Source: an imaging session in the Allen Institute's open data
# A wandering eye changes which layer 2/3 cells see the stimulus

A head-fixed mouse is usually treated as if it looked straight ahead. This one did not. About five times a minute its eye jumped sideways by some 7°, and it often held the new position for many seconds. For the upper layers of its primary visual cortex (V1), that was a large change. A small grating that never moved on the screen evoked more than twice as much activity at one gaze as at another. A photograph seen from two gazes about 12° apart evoked patterns less than half as alike as when gaze was the same. Part of what would pass for unreliable neurons was a report of a shifted retinal image.

The one stimulus that a shift of gaze hardly alters, a grating filling the screen, brought out a second property of the circuit. After a brief onset response, it left total activity almost where it was on a blank screen. It changed which cells were active: those that dominate the blank screen lost two-thirds of their activity, and orientation-tuned cells took their place.

## The circuit and the experiment

V1 holds a map of the retina. Each neuron responds to a small region of the image, its receptive field, and neighbouring neurons look at neighbouring regions. Signals from the thalamus arrive mainly in layer 4 and pass up to the pyramidal cells of layer 2/3. These cells excite one another, recruit local inhibition and send the result to higher visual areas. They are known to fire sparsely.

The recording comes from the Allen Institute's V1 Deep Dive project. A 190-day-old female mouse expressed the calcium indicator GCaMP6s in excitatory neurons. Six planes, 146 to 226 µm deep and nominally 400 µm across, were imaged six times a second for an hour. Counting cells seen in several planes only once leaves an estimated 1,891 neurons. The mouse had no task and ran on its wheel 8% of the time. It saw drifting gratings, either full-screen or in a 30° patch, scattered bright and dark squares, photographs flashed about three times a second, a repeated 30-second film, and five minutes of plain grey.

"Activity" here means the summed size of calcium transients, after removing the glow of the surrounding axons and dendrites, the neuropil. It is usually given as a multiple of the level on grey. Counting faint fluctuations as well shrinks the largest multiples by nearly half but keeps their order. The median cell produced about two detectable transients a minute. These are probably mostly bursts, with many single spikes missed.

The standard properties were in place. Responses peaked about 0.3 s after a grating appeared. The film drove 59% of cells reliably, the set of 118 photographs 31%, the patch 28% and the full-screen grating 27%, where chance would give 1%. Tuning was sharp: in cells selective for full-screen gratings, the orthogonal orientation gave 4% of the preferred response and the opposite direction 26%. Of the cells with a mappable receptive field, 60% responded best to a dark square.

## 1. Receptive fields travel with the eye

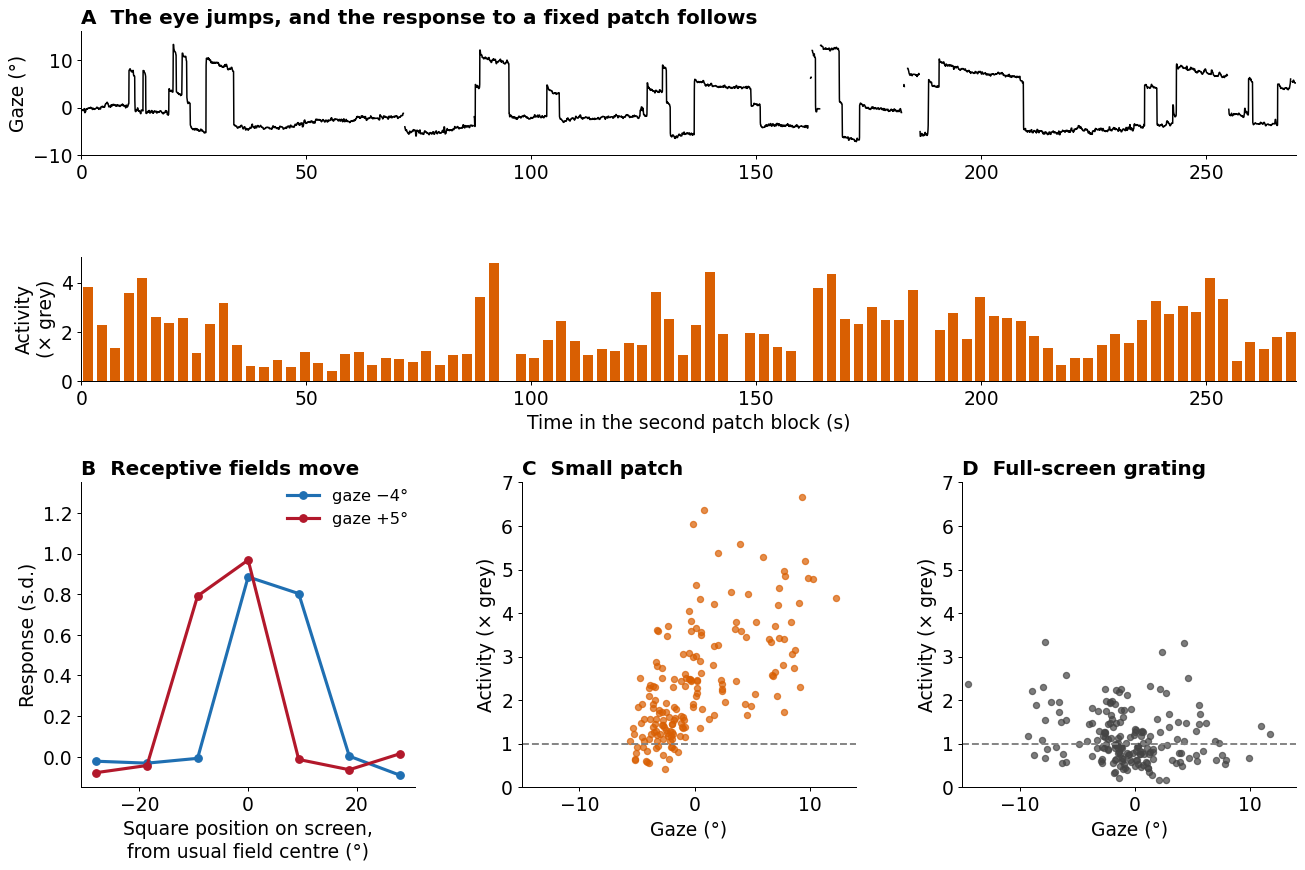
*A: gaze, and the population's response to each showing of the patch. B: the average receptive field of 331 cells at two gazes. C and D: one dot per grating, with the grey-screen level dashed. Positive gaze carries the receptive fields towards the patch.*

The eye made 279 clear saccades, its rapid jumps, mostly along the horizontal. Gaze spent 90% of the time within a range of 14°. When the eye moved, the receptive fields moved across the screen with it. Between two commonly held gazes they shifted by about 8°, nearly a whole mapping square, and kept their shape and strength.

Describing the squares by their place on the retina, instead of on the screen, raised the share of cells with a detectable field from 21% to 26%. It also improved the prediction of held-out responses by about 30%. Eye positions taken from the wrong moments made the prediction worse. The degrees of gaze quoted here are calibrated from this shift, taking a square as 9.3° wide, so the session shows that the fields follow the eye, but cannot show that they follow it exactly one for one.

That V1 is anchored to the retina is long established. What matters here is the scale. Receptive fields in this piece of cortex advanced about 6.5° horizontally for every 100 µm. A typical saccade therefore slides the image about 110 µm across the tissue, roughly ten cell bodies, and hands each detail of the scene to a different set of neighbours.

## 2. Gaze more than doubles the response to a fixed patch

The patch was not centred on these cells. At the usual gaze, their median receptive field lay about 14° to one side of its centre and about 9° off vertically, close to its rim. A few degrees of eye movement could carry many fields into the patch or out of it.

With the eye turned about 4° away from the patch, the population responded at 1.6 times its grey level. With the eye turned about 7° towards it, the response was 3.6 times grey. The share of cells active on a single showing rose from 4.5% to 8.5%. Across 177 showings, gaze and response had a rank correlation of 0.68, and the relation appeared in both of two blocks run over half an hour apart.

Arousal does not explain this. Pupil size correlated with the response at only 0.23. With running and saccades excluded, the two gazes still gave 1.5 and 3.4 times grey. Nor does that eye position simply excite the cortex. Gaze was unrelated to activity on grey (0.06), and its relation to the full-screen response was weak and of the opposite sign (−0.21).

Single cells point to geometry as the cause. Of 521 cells selective for the patch, 57% at least doubled their response when the eye turned towards it, where chance would give about 22%. The gain depended on where a cell was looking. Mapped cells with fields near the side of the patch became about four times as active. Those whose fields were already in line with its middle gained only about a quarter, and those too far out to reach it gained less than half. A general increase in gain would have lifted them all alike.

## 3. A large shift of gaze changes the code more than half an hour does

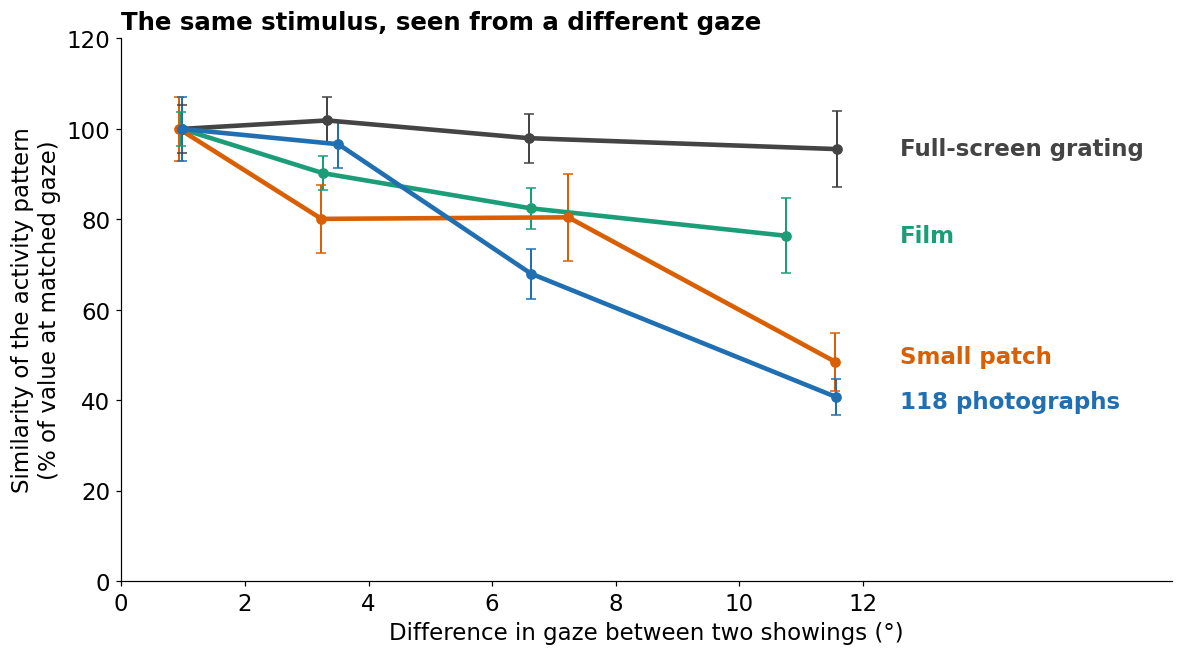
*How alike two showings of the same stimulus are, as the gaze between them differs. Bars are standard errors.*

Two showings of one photograph evoked only modestly similar patterns across the population, even at the same gaze. Their correlation exceeded that between different photographs by 0.13. When gaze differed by more than 9°, this fell to 0.05, or 41% of the matched value (95% interval 31 to 52%). A separate block of twelve photographs gave 39%. The patch kept 49% of its similarity and the film 76%. The full-screen grating, which offers every receptive field the same drifting stripes wherever the eye points, kept 96%.

Such large differences arose in only about one pair of showings in eight. Over all pairs, the wandering eye cost the photographs about a sixth of their similarity, so most of the variation between showings has other sources.

The losses remained when the mouse was still and its pupil size was matched. Elapsed time mattered much less. At matched gaze, film repeats within one block had a similarity of 0.37, and repeats about 29 minutes apart had 0.35. A large gaze difference brought it down to 0.28. The patch also kept its pattern over time, although its response was about a third weaker in the later block, when overall fluorescence had also faded.

Information about orientation largely survived a shift. The patch's orientation could be read from a single showing about 68% of the time using examples from a similar gaze. With equally many examples from the opposite end of the gaze range, it could be read about 65% of the time, against 17% by chance.

Flashed photographs probably suffer most because a cell's response depends on exactly which edge lands in its field. The film may be protected because its motion and changes of brightness extend over wide regions, though its content was not available to check. Other work has shown that changes in behavioural state can masquerade as drift in the cortical code (eLife, 2022, PMC9481246). In this mouse, over one hour, large shifts of gaze disturbed the patterns for photographs, film and patch more than pupil size or running did.

## 4. A full-screen grating swaps the active cells

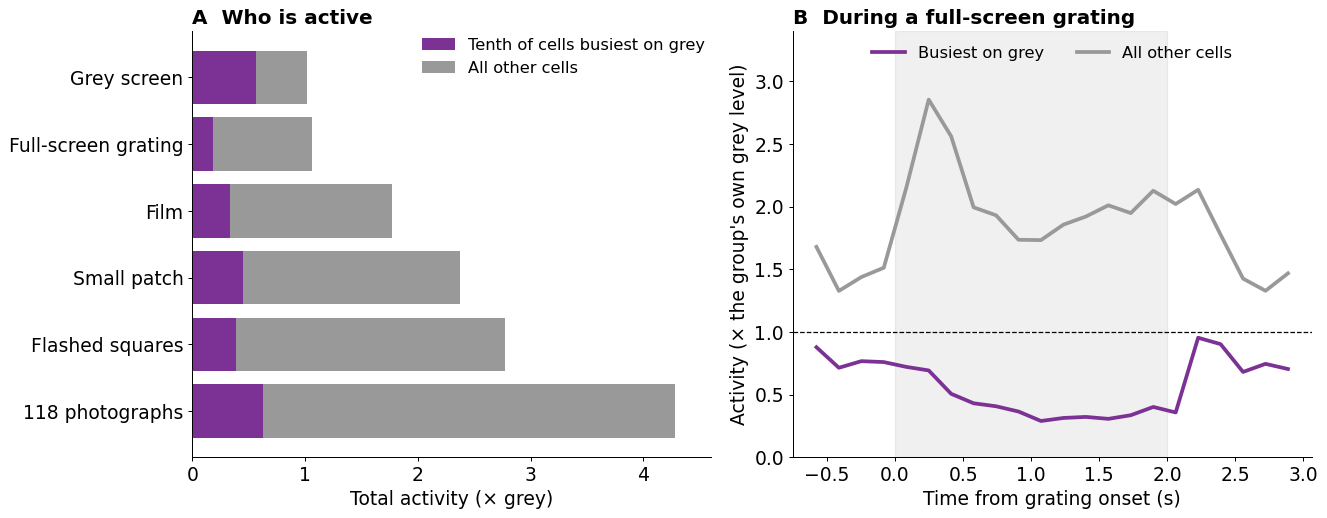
*A: total activity under each stimulus, divided between the cells busiest on grey and all others; gratings are shown after their onset response. B: the two groups during a full-screen grating (shaded). Gratings came only a second apart, and neither group starts from its grey level.*

The full-screen grating was the weakest stimulus at driving the population. Photographs raised activity to 4.3 times grey and scattered squares to 2.8, both with the advantage of three fresh onsets a second. The off-centre patch raised it to 2.4 and the film to 1.8. A full-screen grating reached 1.5 times grey in its first half second and then settled at 1.05, or about 0.9 when the mouse was still and 1.5 when it ran. Only 3.4% of cells were active during a showing, against 3.0% in an equal stretch of grey. Yet its pattern was highly repeatable, with a similarity of 0.47 between showings, compared with 0.32 for the patch.

The flat total hides an exchange. Activity on grey was very unequal: the busiest tenth of the cells, picked in the first half of the grey period, produced 55% of all activity in the second half. During a full-screen grating these 189 cells fell to a third of their grey level, and their share dropped to 17%. The fall developed over about a second and reversed within about a quarter of a second of the grating's end. It was widespread but not universal: 72% of the group declined. Meanwhile the fifth or so of all cells that were tuned in one grating block ran at about three times their grey level in the other, or just under twice if faint fluctuations are counted.

The busy cells had not merely been caught in a lively spell. They were just as active in short grey gaps up to half an hour later, and on blank trials among the gratings. Their suppression appeared in both grating blocks and held at matched pupil size in the still mouse. It also depended on the stimulus. The small patch left them at 80% of their grey level, the film at 59% and the 118 photographs at about their grey level.

The probable mechanism is surround suppression. Somatostatin interneurons in layer 2/3 are known to pool excitation over a wide area, respond best to large gratings and inhibit pyramidal cells (Adesnik and colleagues, Nature, 2012). Such inhibition would remove the activity of cells that idle near threshold, and spare those whose input closely matches the grating. No interneurons were recorded here, and reduced input from layer 4 or the thalamus could contribute.

## 5. The population follows movements and does not announce them

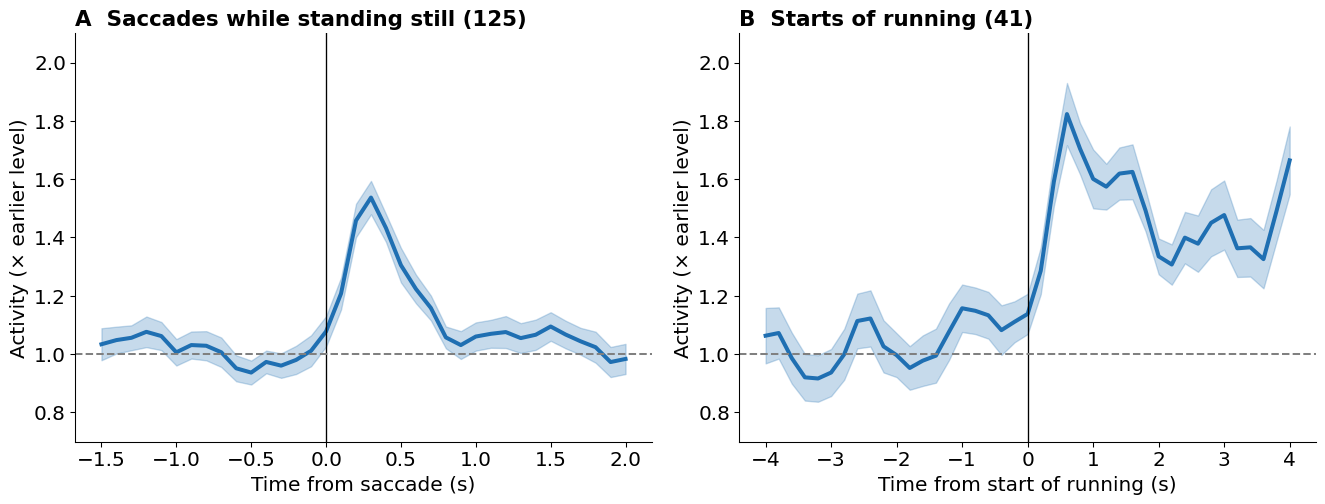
*Population activity around saccades and starts of running, with standard errors.*

Saccades also left a brief mark of their own. For 125 isolated saccades made while the mouse stood still, activity rose by 39% over the next half second or so. It peaked at 0.3 s and was back near baseline by 0.8 s. In the 0.4 s before the saccade it was unchanged, at 99% of its earlier level. Across all saccades, including those made while running, 10% of cells were individually excited. A large Allen Brain Observatory survey, using different criteria across many areas and cell types, found 9% of cells saccade-responsive (eNeuro, 2023, PMC10506534).

Running was similar. In the second before 41 starts, activity was 11% higher, which was within chance variation. In the second after, it was 58% higher, though neuropil and movement of the brain may contribute to these rises. Eye and legs tended to move together: 66% of starts had a saccade within a second, against 14% expected by chance, and the saccade usually came second. The 14 starts without a detected saccade still raised activity by 39%, so running probably has an effect of its own.

The sweep of the image across the retina probably supplies part of the saccade response. V1 is also known to receive a non-visual saccade signal from the pulvinar nucleus of the thalamus, which begins just before the eye moves (Miura and Scanziani, Nature, 2022). The 21 saccades on the grey screen raised activity by 36%, which fits such a signal. But the evidence is marginal (p = 0.05), some of them came with body movement, and the screen's edges still moved on the retina. A lead of tens of milliseconds would be invisible at this imaging rate. What the session argues against is a slow build-up across the population before the mouse acts.

## 6. The order of pictures matters, and a looped sequence fades

The 118 photographs came in two fixed orders, so each had two different predecessors. At matched gaze, two showings of a photograph correlated at 0.17 when the order was the same and 0.09 when it differed. A cell's response to its best photograph, measured on held-out showings, was 24% smaller in the other order.

About half of the gap in correlation can be accounted for by responses to neighbouring pictures spilling over in time, whether as continued firing or lingering calcium. The remainder suggests that the cells respond partly to the change from one picture to the next. Adaptation in the retina and thalamus could be enough to produce that, although the slow indicator makes the split uncertain.

Gratings, separated by a second of grey, showed no detectable fatigue. After a grating of the same orientation, the tuned response was 7 to 20% larger than after a very different one, which was within chance variation. The same cells were already more active before the second grating began, so carry-over could have hidden a modest loss.

The response did fade under rapid repetition. When twelve photographs looped 40 times in two and a half minutes, activity fell from 4.6 times grey in the first ten loops to 2.9 in the last ten. Running, pupil size and gaze did not account for the decline. The film, which came round only every 30 s, drove the cells about equally in its early and late blocks. One reading is that adaptation here builds up over many closely spaced repeats. The loops came straight after five minutes of grey, however, so the cells may also have been adapting to flashed pictures of any kind.

## 7. Few cells are indifferent to everything

Although each kind of stimulus except the film engaged only about a third of the cells or fewer, just 237 cells, or 12.5%, were selective for nothing shown. That share fell to about 4% when smaller transients were counted. They were mainly the quiet ones, with a median of 1.0 transient a minute against 2.4 for the rest. They made up 30% of the least active quarter of the population and under 3% of the most active quarter. They were not a hidden class of movement cells: 8% of them responded to saccades, no more than in the whole population.

As a group they still registered the screen, weakly. Their activity during the photographs was about twice their grey level, against four times in other cells. It was about 1.5 times grey when only large transients were counted and the neuropil was subtracted in full, so leakage from the neuropil may supply part of the rise but probably not all. Their responses to the film were faintly repeatable, correlating at 0.10 between alternate repeats, against 0.50 in other cells. Most are probably ordinary visual neurons whose responses were too rare or too faint to detect. Neurons that never fired would largely have escaped detection, so the truly silent fraction is unknown.

## What this session adds

These are observations from one hour in one mouse, and the large effect of gaze on the patch owes much to the patch sitting at the edge of the recorded fields. Within those limits, layer 2/3 appears as a sparse and fairly stable code for the image on the retina. A shift of about 12° removes half or more of the likeness between its responses to a photograph or a small patch, while the patch's orientation stays readable. Any steadier representation of the scene presumably arises further along the pathway. Its total activity is also a poor guide to what it is signalling: a blank screen and a full-screen grating produced nearly the same amount, carried largely by different cells.

